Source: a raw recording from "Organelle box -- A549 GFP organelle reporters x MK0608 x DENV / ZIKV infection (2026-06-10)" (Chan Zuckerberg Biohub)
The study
Live human A549 lung adenocarcinoma cells carry one GFP organelle marker and one mCherry virus reporter, and are filmed with or without dengue or Zika virus, in MK-0608 (an inhibitor of viral genome replication) or its solvent DMSO.

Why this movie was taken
It is one of 16 fields of well C6 (Zika virus, DMSO), part of a collection comparing infection and drug arms; fields may overlap and are not independent replicates. Top left: GFP-G3BP1, a stress granule marker. Top right: label-free phase, one plane. Bottom left: mCherry pAL17, a Zika translocation sensor; from general knowledge, such sensors are anchored in the endoplasmic reticulum and move to the nucleus when cut by the viral protease. Bottom right: merge, GFP green, mCherry magenta. Spinning-disk confocal; GFP is a maximum projection that may not span the whole cell depth. 0.352 µm per pixel; gamma 0.7, fixed contrast, bright parts can saturate; no bleaching, drift or focus correction. Four frames, 0, 6, 12 and 18 h after the first; filming began a few hours after virus was added, dose not given. Cells can move, divide or detach unseen between frames.

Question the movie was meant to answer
Do the distributions of G3BP1 and of the Zika sensor change over 18 h in cells given virus without the drug, and if so when, in which cells, and are the two related?

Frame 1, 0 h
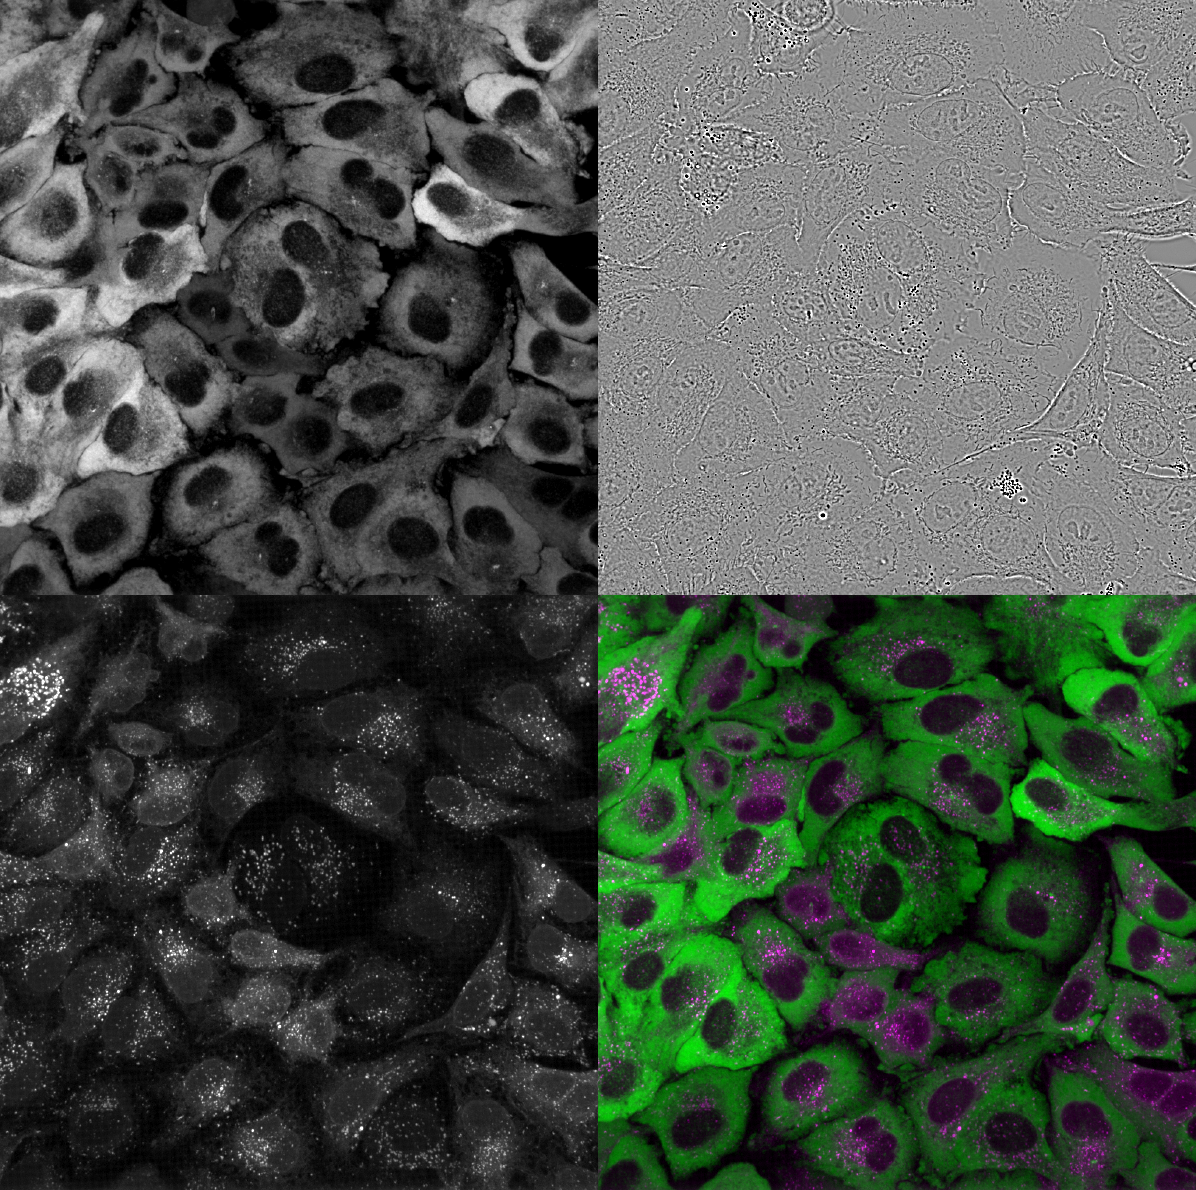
These A549 lung epithelial cells form a nearly confluent sheet, and a few hours after Zika was added they look unstressed by the G3BP1 criterion. G3BP1 is an RNA-binding protein that is normally dispersed in the cytoplasm. When translation initiation stalls, for example after double-stranded RNA activates PKR, it binds the released mRNAs and condenses into stress granules. Here it fills the cytoplasm smoothly and is excluded from nuclei; the sparse fine specks in some cells also occur in uninfected fields of this dataset and fall short of clear stress granules. Its level varies severalfold between neighbours, probably reflecting unequal transgene expression.

Zika translates its genome on the endoplasmic reticulum, where the NS2B-NS3 protease cuts the viral polyprotein. The sensor should be cut there too, freeing mCherry to enter the nucleus. At present the sensor still looks largely uncut: in many cells it forms a weak reticular haze and a thin rim around the nucleus, as an ER-anchored protein would, and few nuclei rise much above their cytoplasm. The brighter perinuclear puncta are probably lysosomes or aggregates, since mCherry resists lysosomal degradation; they need not mark infection, and uninfected cells have them too. A few small central cells carry more diffuse sensor, with faint nuclear signal, but little G3BP1, so faint nuclear mCherry is part of the baseline.

With replication uninhibited, the test is whether nuclear sensor and G3BP1 granules appear, and whether they do so in the same cells.

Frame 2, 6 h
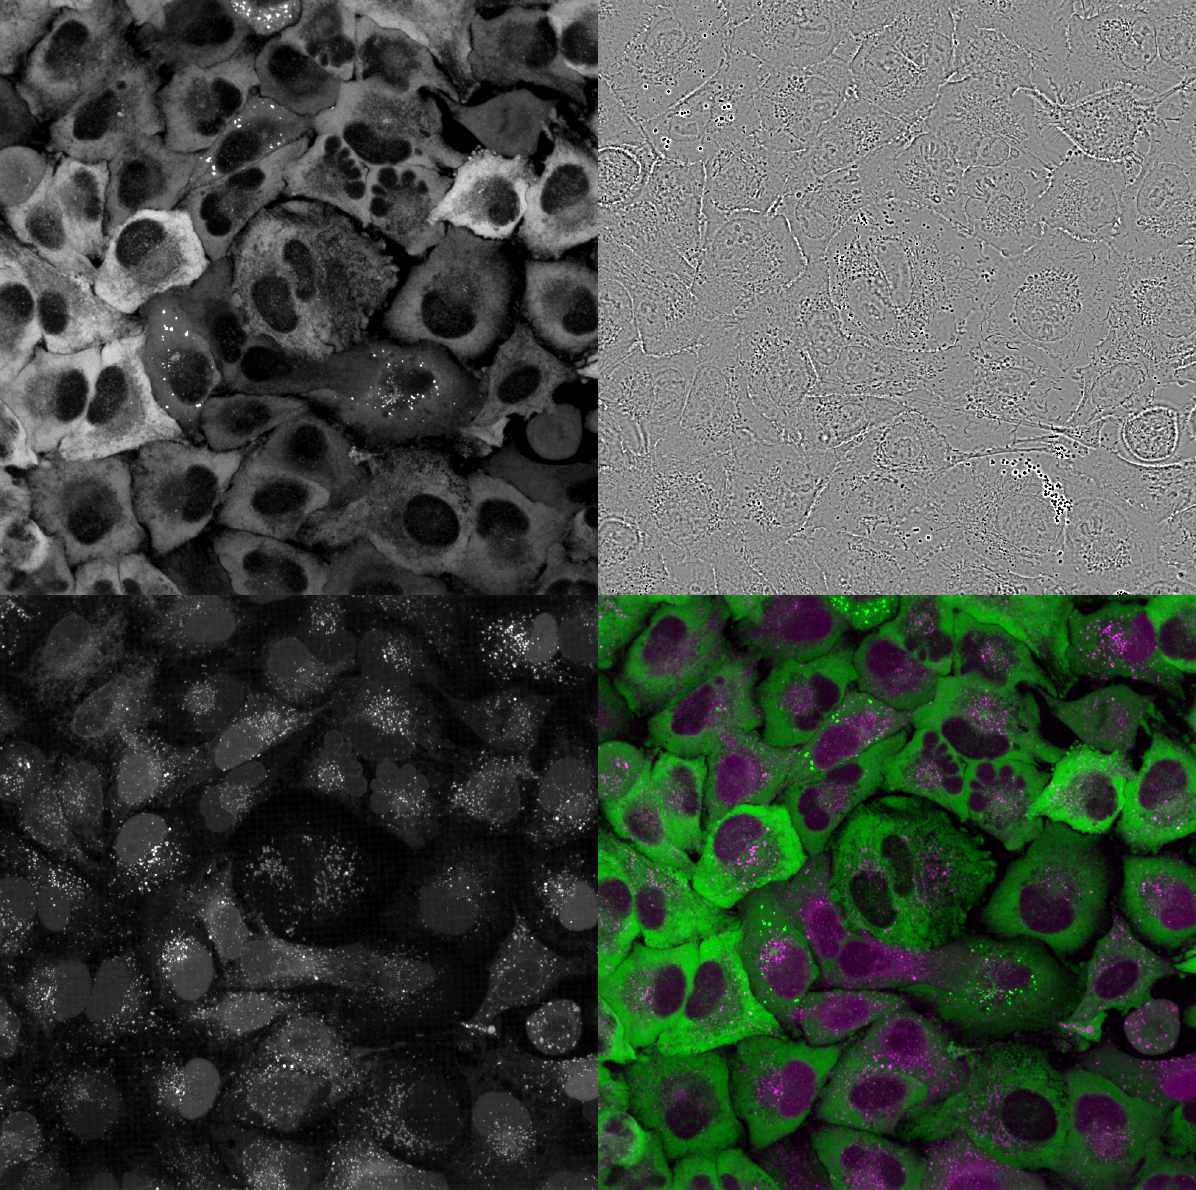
By 6 h, many cells have probably begun making active Zika protease: mCherry now fills their nuclei smoothly, often above the surrounding cytoplasm, as expected if the sensor is being cut from the ER. The rise varies between cells, but uninfected cells filmed in parallel show no such shift over these 6 h, nor does a Zika field held in MK-0608, which favours viral replication as the cause. The giant binucleate cell's nuclei stay dark, but it has little diffuse sensor to report cleavage.

About four cells have condensed G3BP1 into bright cytoplasmic granules, probably stress granules formed as translation initiation stalls, perhaps through PKR sensing viral RNA. The granules are separate from the mCherry puncta, and several very high G3BP1 expressers remain smooth, so overexpression alone does not explain them. Two granule-bearing cells have clear nuclear sensor and another has only weak signal, while many sensor-positive nuclei lack granules. Granules therefore mark a minority; Zika is known to suppress their assembly (PMC6613768), but six-hour gaps could also miss transient ones.

Two adjacent cells above the giant cell have strongly lobed nuclei. Their sensor signal is modest but already about twice as strong in the lobes as in the cytoplasm, with smooth G3BP1, so cleavage has probably started there too. Similar lobed nuclei occur in uninfected fields, so the shape itself need not come from infection.

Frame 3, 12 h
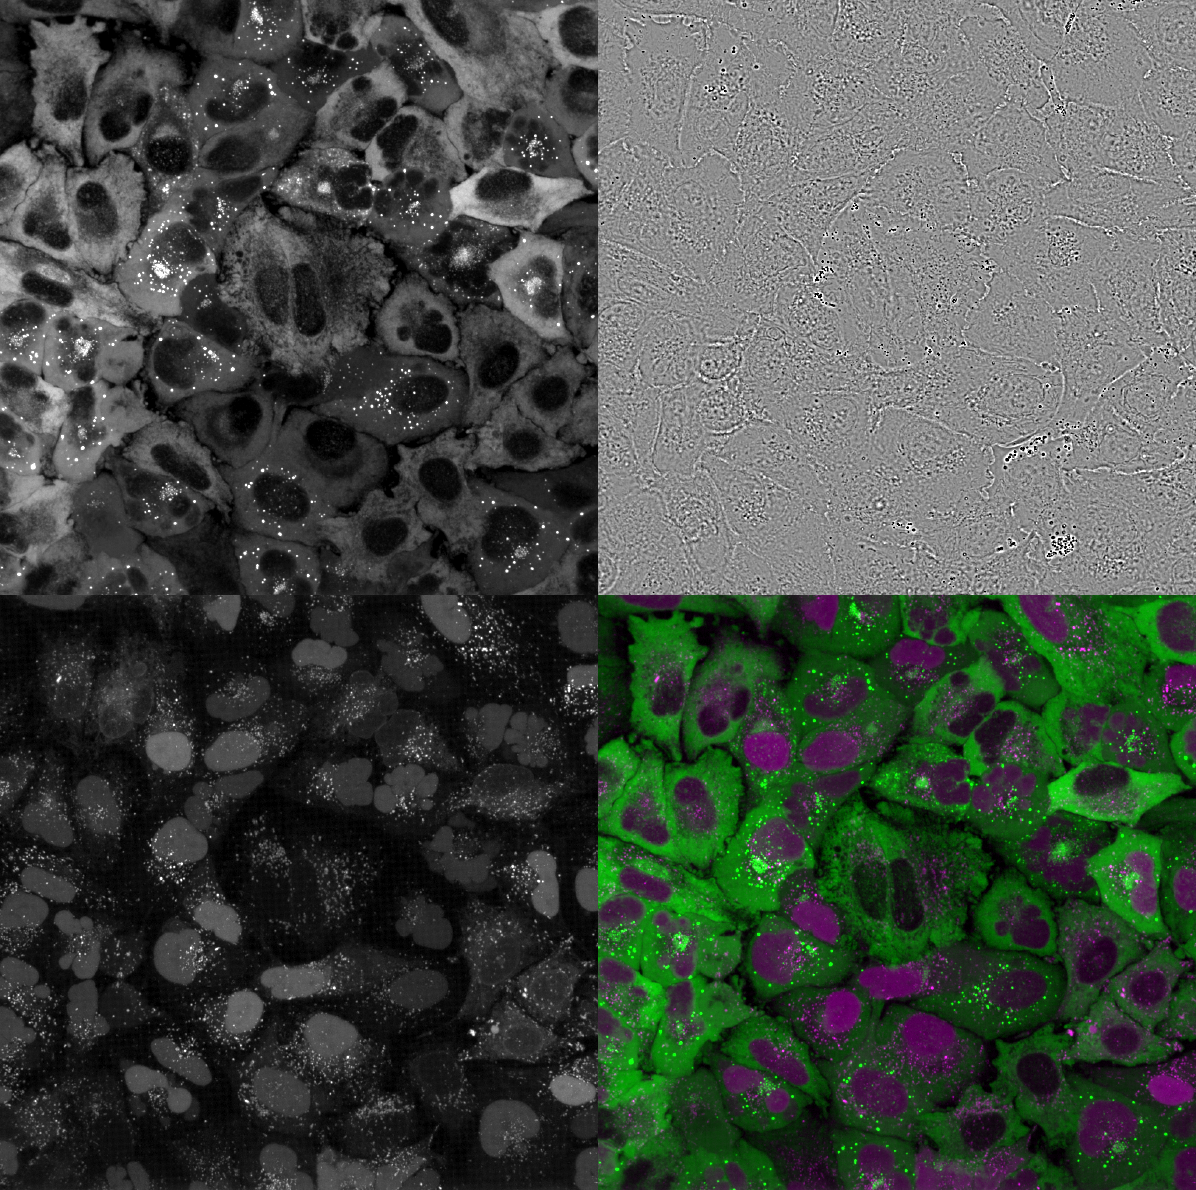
Stress granule assembly has spread to roughly twenty cells, mostly those where the Zika sensor now fills the nucleus above a depleted cytoplasm, suggesting that protease activity and translational stress rise together. Uninfected fields show no comparable granules. The bright G3BP1 expresser beside the giant cell shows the order: nuclear sensor without granules at 6 h, then many granules now. Probably viral RNA, or ER stress acting through PERK, slows initiation faster than Zika can suppress assembly.

Granules are not always a one-way step. At least two cells with granules at 6 h still have them, so these are either long-lived or reformed. But the sensor-positive granule cell up and to one side of the giant cell is matched now, by position and neighbours, to a cell with an even stronger nuclear sensor and almost smooth G3BP1. Its granules have probably dissolved while protease activity continued, as expected if Zika's suppression of stress granules can win for a time.

Many cells also gather finer G3BP1 foci beside the nucleus, where Zika replication compartments usually form. In fixed infected cells G3BP1 colocalises with viral double-stranded RNA (PMC6613768), so recruitment there is plausible but untested here. Several other strongly sensor-positive nuclei still lack granules, so cleavage alone is not sufficient, while the giant cell and several others remain smooth with little nuclear sensor.

The two lobed-nucleus cells have gained granules, and their nuclear sensor has strengthened to several times the cytoplasmic level. More nuclei are lobed, but uninfected cells also have many lobed nuclei by this time, so lobing cannot be read as a sign of infection.

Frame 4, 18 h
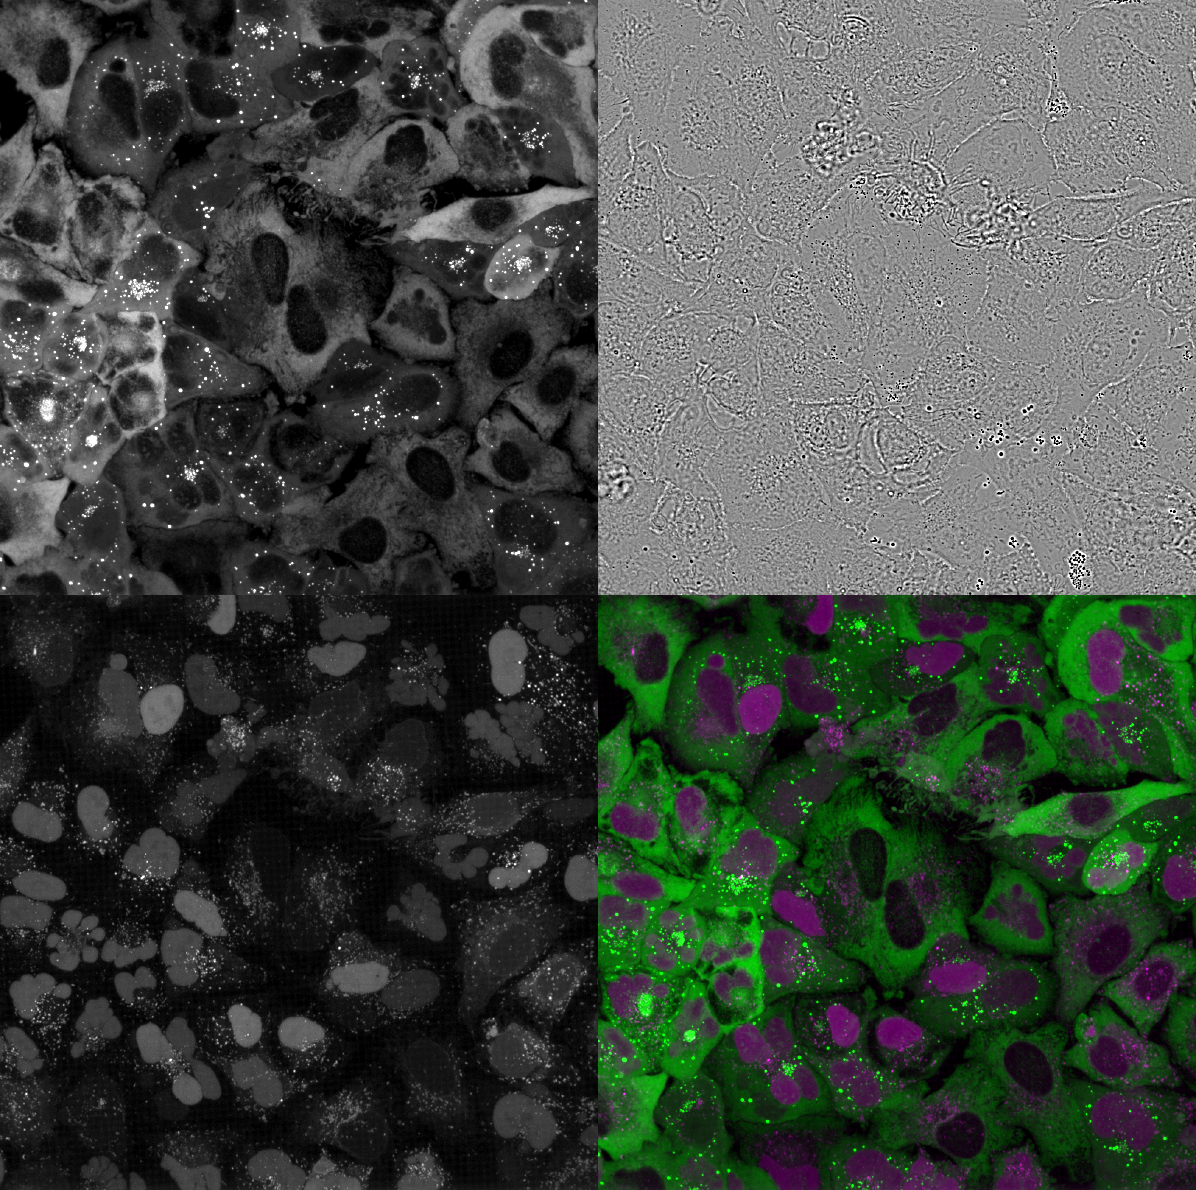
Some infected cells are now probably dying, while stress granules persist in survivors rather than spreading much further. Above the giant cell, three clumps of blebbed remains have appeared, some holding mCherry puncta but no intact nucleus. Two lie near where the granule-bearing cells with lobed nuclei sat at 12 h. The third lies where a cell with strong nuclear sensor but almost smooth G3BP1 had been, so cells probably die with or without granules in the preceding frame. Their deaths went unseen, and this movie cannot show whether translational arrest or other viral damage caused them.

The bright G3BP1 expresser beside the giant cell keeps its granules, with a dense cluster still next to the nucleus as at 12 h. Elsewhere, several lobed nuclei curve around such clusters. In other work, Zika replication vesicles collect on one side of the nucleus at the microtubule-organising centre in A549 cells, inside a microtubule cage (PMC13288479), so they could press on it. But uninfected cells filmed in parallel, which have no granules, also have many multi-lobed nuclei at this age. Lobing therefore looks largely a property of these cells in culture, and any added effect of infection is unproven.

The two readouts remain linked but separable: a bright expresser near the edge of the field has strong nuclear sensor and smooth G3BP1, while the giant cell still shows neither change. Uninfected fields still show neither change. In an MK-0608 Zika field both have appeared by now, but later than here, which ties them to replication while suggesting the drug delayed rather than abolished it.

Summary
Zika translates its polyprotein on the endoplasmic reticulum, where viral protease should cut the sensor and free mCherry to enter the nucleus. Replicating viral RNA can also activate PKR, and ER stress can activate PERK; either stalls translation initiation so that G3BP1 and mRNAs condense into stress granules. Neither response was clear at 0 h: G3BP1 was mostly smooth, and the sensor showed an ER-like haze and nuclear rim plus puncta. By 6 h many nuclei held sensor, probably reporting protease activity, but only about four cells had obvious granules. By 12 h roughly twenty cells had granules, mostly alongside nuclear sensor that now exceeded a depleted cytoplasm, while one sensor-positive cell had probably lost its granules. By 18 h granules persisted in many cells, some clustered beside the nucleus, and three clumps of blebbed remains lay above the giant cell, where two granule-bearing cells and one nearly smooth, sensor-positive cell had been. The responses were uneven throughout: the giant binucleate cell showed neither, and some sensor-positive cells stayed smooth. PKR or PERK activation, translational arrest and viral RNA were not measured, so that pathway is inferred.

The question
Largely answered for this field. Both distributions change. Sensor enters many nuclei between 0 and 6 h; G3BP1 granules appear in a few cells by 6 h and spread mainly between 6 and 12 h, with both still present at 18 h. Bright G3BP1 foci in the field number about 20, 70, 440 and 530 at the four times. They are associated: most granule-bearing cells have nuclear sensor, and the bright expresser beside the giant cell gained sensor by 6 h and granules by 12 h. The link is not strict, since many sensor-positive cells lack granules, one cell had granules at 6 h with only weak nuclear sensor, and another probably lost granules while its nuclear sensor rose. Comparison fields support attribution to Zika: another field of this well follows the same course, and three uninfected fields gain no granules, with no nuclear accumulation in the two whose sensor was measured. One MK-0608 Zika field shows nuclear sensor from 12 h and granules only at 18 h, so the drug appears to delay both by about 6 h rather than prevent them. Few fields and six-hour gaps limit the ordering.

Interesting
Lobed nuclei are conspicuous from 6 to 18 h, often around G3BP1 clusters, but uninfected fields without granules also have many by 12 to 18 h. Crowding, faulty mitosis or a trait of this cell line may explain most of it, with replication compartments adding indentation in some cells. Confidence is fairly high that lobing is not specific to infection, low on any added effect. Test by scoring all arms blind, imaging lamin, tubulin and NS3, and filming faster.

One cell below the giant cell has granules at 6, 12 and 18 h, whereas another granule cell was probably smooth by 12 h and replaced by remains at 18 h. Arrest may be sustained in some cells and reversed in others, or granules may repeatedly reform. Confidence is fairly high in the first cell's granules, moderate in the second cell's identity, low in continuity. Film every few minutes, measure puromycin incorporation, and add cycloheximide, which should dissolve true stress granules.

Some G3BP1 gathers in dense perinuclear clusters by 12 h, still present at 18 h. These could be granules collected by microtubule transport, or G3BP1 recruited to replication sites, since G3BP1 colocalises with double-stranded RNA in Zika-infected cells (PMC6613768). Confidence is moderate in clustering, low in mechanism. Stain for double-stranded RNA, NS3, eIF3 and poly(A) RNA, and try nocodazole.

